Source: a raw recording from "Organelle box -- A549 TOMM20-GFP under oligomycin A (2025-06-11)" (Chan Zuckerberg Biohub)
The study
Live, uninfected A549 human lung adenocarcinoma cells, GFP-tagged at the endogenous TOMM20, were given oligomycin A (0.5 or 5 uM), which blocks mitochondrial ATP synthase, or DMSO vehicle, 3 h or 21 h before the first frame, then imaged on a spinning-disk confocal. There are nine fields per condition, one well each; fields of one well may overlap and are not independent replicates.

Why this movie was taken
It is one field of well 05, oligomycin A 0.5 uM given 3 h before the first frame, in a collection comparing dose and exposure time with vehicle. Nobody chose it for what it shows. Top left: TOMM20-GFP (mitochondrial outer membrane), a maximum projection that may not span the cells' whole depth. Top right: brightfield, one plane. Bottom left: nuclear stain. Bottom right: merge, GFP green, nuclei magenta. 0.349 µm per pixel. Only 3 frames, at 3, 4 and 5 h after treatment, so cells can move, divide or detach unseen between them. Contrast is fixed, gamma 0.7; the brightest parts can saturate. Bleaching, drift and focus are not corrected. There is no pre-treatment frame.

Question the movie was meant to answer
Do the mitochondria, nuclei or cell shape change between 3 and 5 h after 0.5 uM oligomycin A, and if so, how?

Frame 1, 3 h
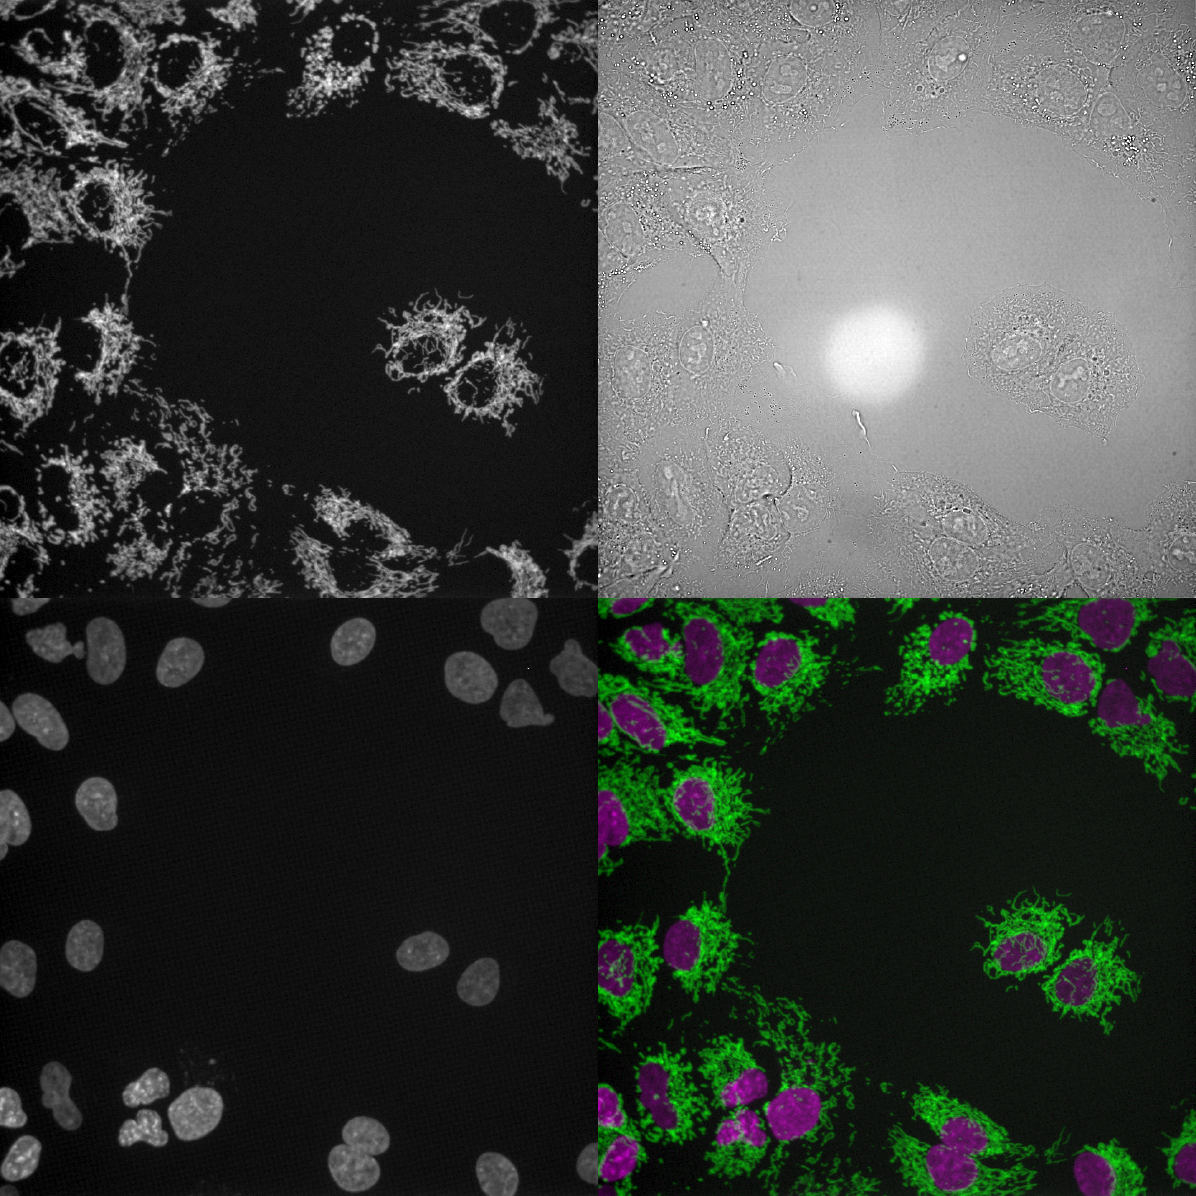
These A549 cells are epithelial-like lung cancer cells that normally make ATP by both glycolysis and respiration. In their mitochondria, the respiratory chain pumps protons out across the inner membrane, and ATP synthase lets them back in to make ATP. Oligomycin blocks that return path, so respiration slows, membrane potential tends to rise, and cells lean on glycolysis. In RPE1 cells made to depend on respiration, but not in glycolytic ones, oligomycin triggers cleavage of the fusion protein OPA1 within 4 h, probably by the protease OMA1 (PMC4021475); that would tip the network toward fragments. TOMM20-GFP, on the outer membrane, reports mitochondrial shape and distribution, not potential or ATP.

Three hours into treatment, the cells still look viable: they lie flat and spread around a cell-free gap, with smooth nuclear outlines in most and clear nucleoli in brightfield. Most keep long, branched mitochondria packed around the nucleus and reaching outward, most clearly in the isolated pair, so fusion has not collapsed. Loosely scattered, curled tubules fill one broad cell at the lower left, and the top-centre cell at the gap already has shorter pieces. Vehicle cells at the same time have mitochondrial pieces of similar typical length (about 2.8 µm), so this dose has not visibly shortened the network here. Beside the broad cell, two small, lobed, brightly stained nuclei could be daughters of a recent division or simply abnormal in shape. Lobed nuclei also occur under vehicle, so their shape need not reflect oligomycin.

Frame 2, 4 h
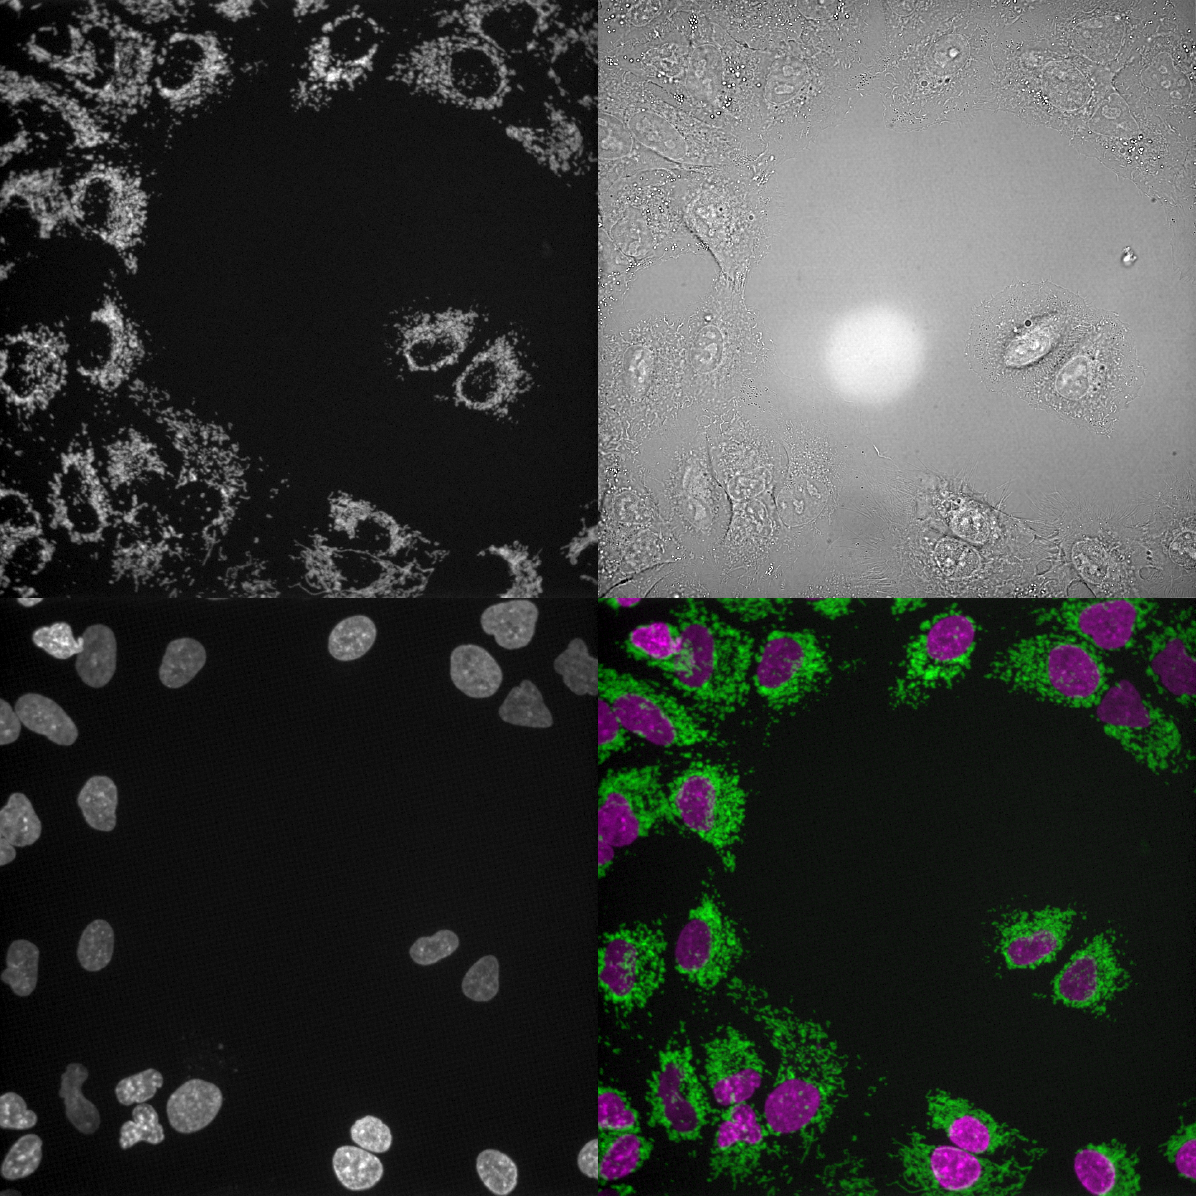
Across nearly the whole field, the mitochondrial network breaks up within this hour; the typical mitochondrial piece shortens from about 2.8 to 2.1 µm. In the isolated pair, the long branched tubules become short rods and dots drawn in around the nucleus, and the thin mitochondrial strand linking two cells at the left edge of the gap is gone. Individual mitochondria stay resolved, so defocus alone does not explain it. The bottom-centre pair keeps some long tubules, so cells differ in timing or sensitivity.

Fission is now probably outpacing fusion, perhaps through OPA1 cleavage or AMPK-driven DRP1 recruitment. Vehicle cells shorten less over this hour (2.8 to 2.4–2.6 µm), which suggests a drug contribution. But cells given the same dose 21 h earlier also start imaging with tubules and fragment in their first imaged hour, so light stress probably helps trigger the break-up in drug-sensitised cells. This rests on one or two fields per condition.

The isolated cells keep their thin spread margins while their mitochondria and nuclei draw inward; the nuclei lose about 15–25% of their area, and one cell thickens around its nucleus. Several nuclei stain more brightly. In the bottom-centre pair the stain more than doubles while nuclear area falls only about 10%, so more bound dye is likelier than compaction alone. The two lobed nuclei keep their shape. No cell clearly dies.

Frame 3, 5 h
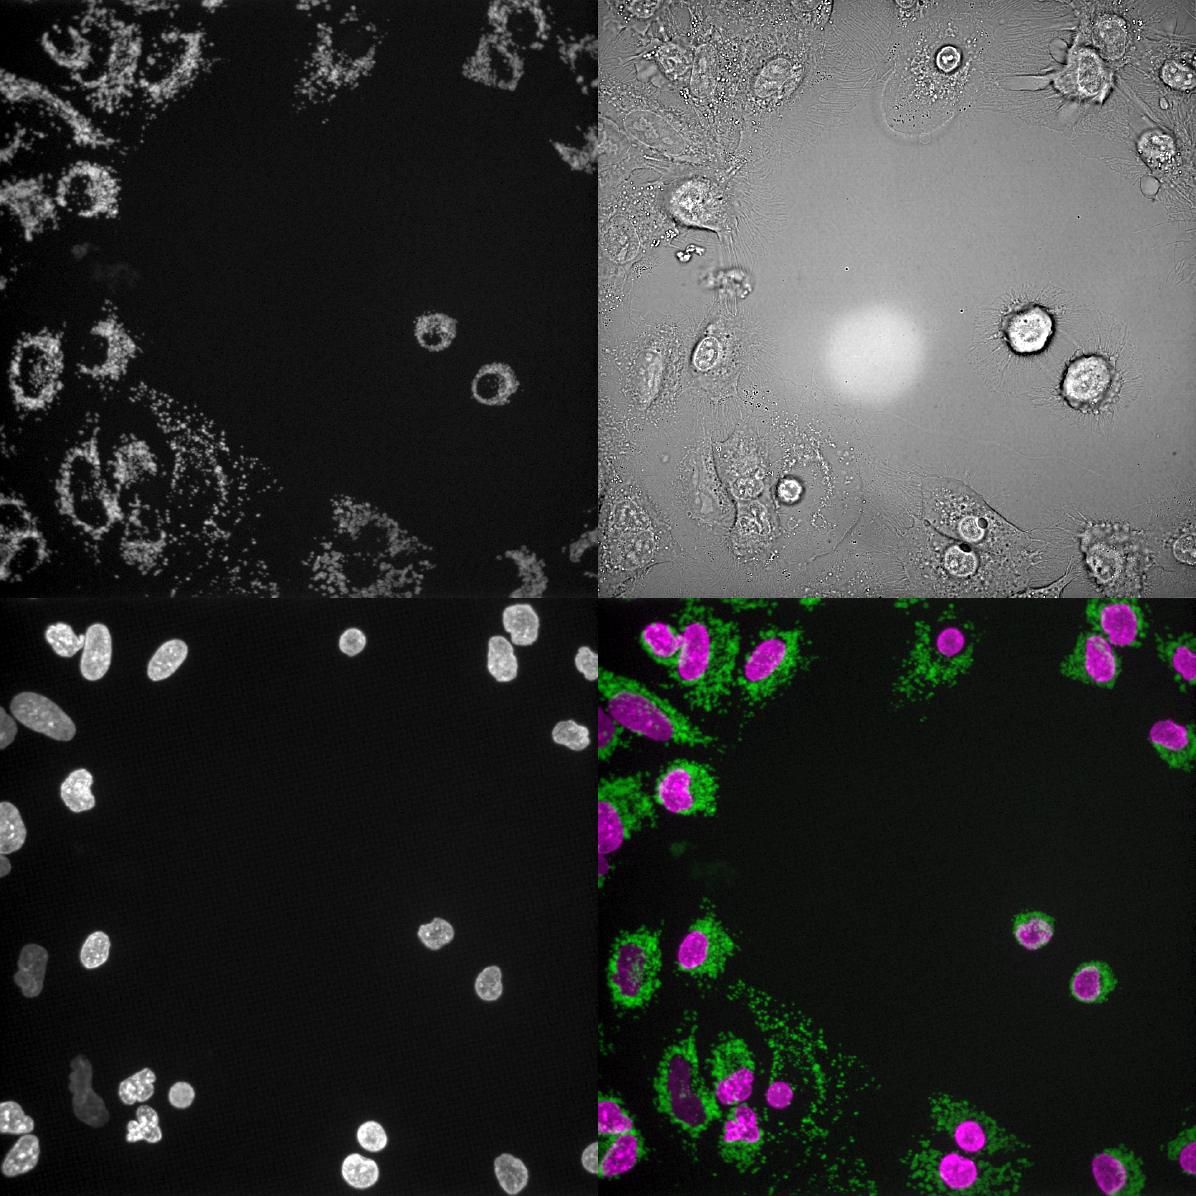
Injury now progresses to cell collapse, and probably death, by two routes. In the top-centre cell, the broad lower-left cell and the bottom-centre pair, nuclei shrink into rounded, intensely stained bodies (pyknosis) while the cytoplasm stays spread; the first two lose about two-thirds to three-quarters of their area. The top-centre cell's margin swells into a thin dome, favouring necrosis-like failure of volume control over classic apoptosis, since these nuclei do not fragment. The broad cell's mitochondria are compact, separate dots. Those of the bottom-centre pair have lost their tubules and become swollen spheres, some with hollow centres, which suggests matrix swelling.

The isolated pair, several upper-right cells and a cell on the gap's left edge instead contract, leaving retraction fibres; some upper-right cells also bleb. Mitochondria ring the pair's still-textured nuclei, so this is not mitosis. Probably adhesion fails as actomyosin pulls inward, possibly early apoptosis.

Nuclear shrinkage and brighter staining reach most cells, including flat ones at the upper left whose margins pull back. The least affected are a few left-side cells, whose nuclei keep their size although their mitochondria are fragmented; two of these nuclei stay dim. The lobed nuclei persist, somewhat smaller.

Cells in a vehicle well at this time also contract onto retraction fibres, and some of their nuclei shrink and brighten, one becoming small and round. Oligomycin is therefore not needed for this collapse. Light damage, perhaps sensitised by nuclear dye, is the likelier shared cause, and the drug may add to it. Less-illuminated and dye-free wells would separate these.

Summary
Mitochondria constantly fuse and divide, and ATP synthase uses the proton gradient across their inner membrane to make ATP. Oligomycin blocks that step, leaving cells to rely on glycolysis. TOMM20-GFP shows mitochondrial shape, not ATP or potential.

At 3 h, most cells are flat and spread, with long, branched mitochondria, so three hours of drug had not collapsed the network. By 4 h, most mitochondria are rods and dots, suggesting that fission outpaces fusion. In the isolated pair, mitochondria and nuclei draw inward while the cell margins stay spread, and several nuclei stain more brightly.

By 5 h, cells diverge. Four nuclei (top-centre cell, broad lower-left cell, bottom-centre pair) have become small, round and intensely stained within still-spread cytoplasm, and the top-centre cell's margin swells into a thin dome. The bottom-centre pair's mitochondria are swollen spheres. The isolated pair, upper-right cells and a cell on the gap's left edge contract. A few left-side cells stay flat, with fragmented mitochondria and little nuclear change. Death is likely in the pyknotic cells but was not measured.

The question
Yes, all three change. The typical mitochondrial piece shortens from about 2.8 to 2.1 µm between 3 and 4 h and to 1.7 µm at 5 h. Nuclear area barely changes in most cells by 4 h, then falls by about a third (median) at 5 h as staining rises roughly threefold; four nuclei are pyknotic. Cell outlines hold at 4 h, then several cells contract strongly at 5 h.

Oligomycin is not needed for the cell collapse: a vehicle field also shows contraction, retraction fibres and shrunken, bright nuclei at 5 h, while a second field from this oligomycin well shows milder nuclear shrinkage. Light and dye are likely contributors. Early mitochondrial break-up is greater in the oligomycin fields compared than in vehicle, so the drug probably adds to it. With one or two fields per condition, this remains tentative.

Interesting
1. The drug may sensitise mitochondria to imaging. Cells given this dose 21 h before imaging also begin with tubules, then fragment within an hour, as they do here after 3 h of drug; vehicle cells shorten less over that hour. Break-up seems to follow the start of imaging more than the time in drug. At 5 µM, mitochondria are already short in the first frame, so dose also matters. Moderate to low confidence. Test: vary light dose, with unimaged wells fixed at matched times, with and without DRP1 or OMA1 loss.

2. Nuclei that take up less dye may be spared. In the bottom-centre pair at 4 h, stain more than doubles while area falls about 10% and tubules persist; both nuclei are pyknotic an hour later. The elongated lower-left nucleus and one above it stay dim, and their cells stay flat. A549 cultures contain Hoechst-exporting cells with raised ABCG2 (PMC2234429), though the dye here is not named. Low confidence: early brightening predicts later shrinkage in a second oligomycin field and a vehicle field, but not here, and the broad cell's nucleus collapses without brightening first. Test: vary dye and light dose, omit dye, or block ABCG2.

3. Neighbours share fates: both isolated cells contract, while both bottom-centre nuclei become pyknotic. In the vehicle field, too, contracting cells cluster at a free edge, so position or local contacts may matter as much as shared ancestry. Low confidence. Test: track lineages before treatment, then compare sisters with unrelated neighbours at edges and in the interior.

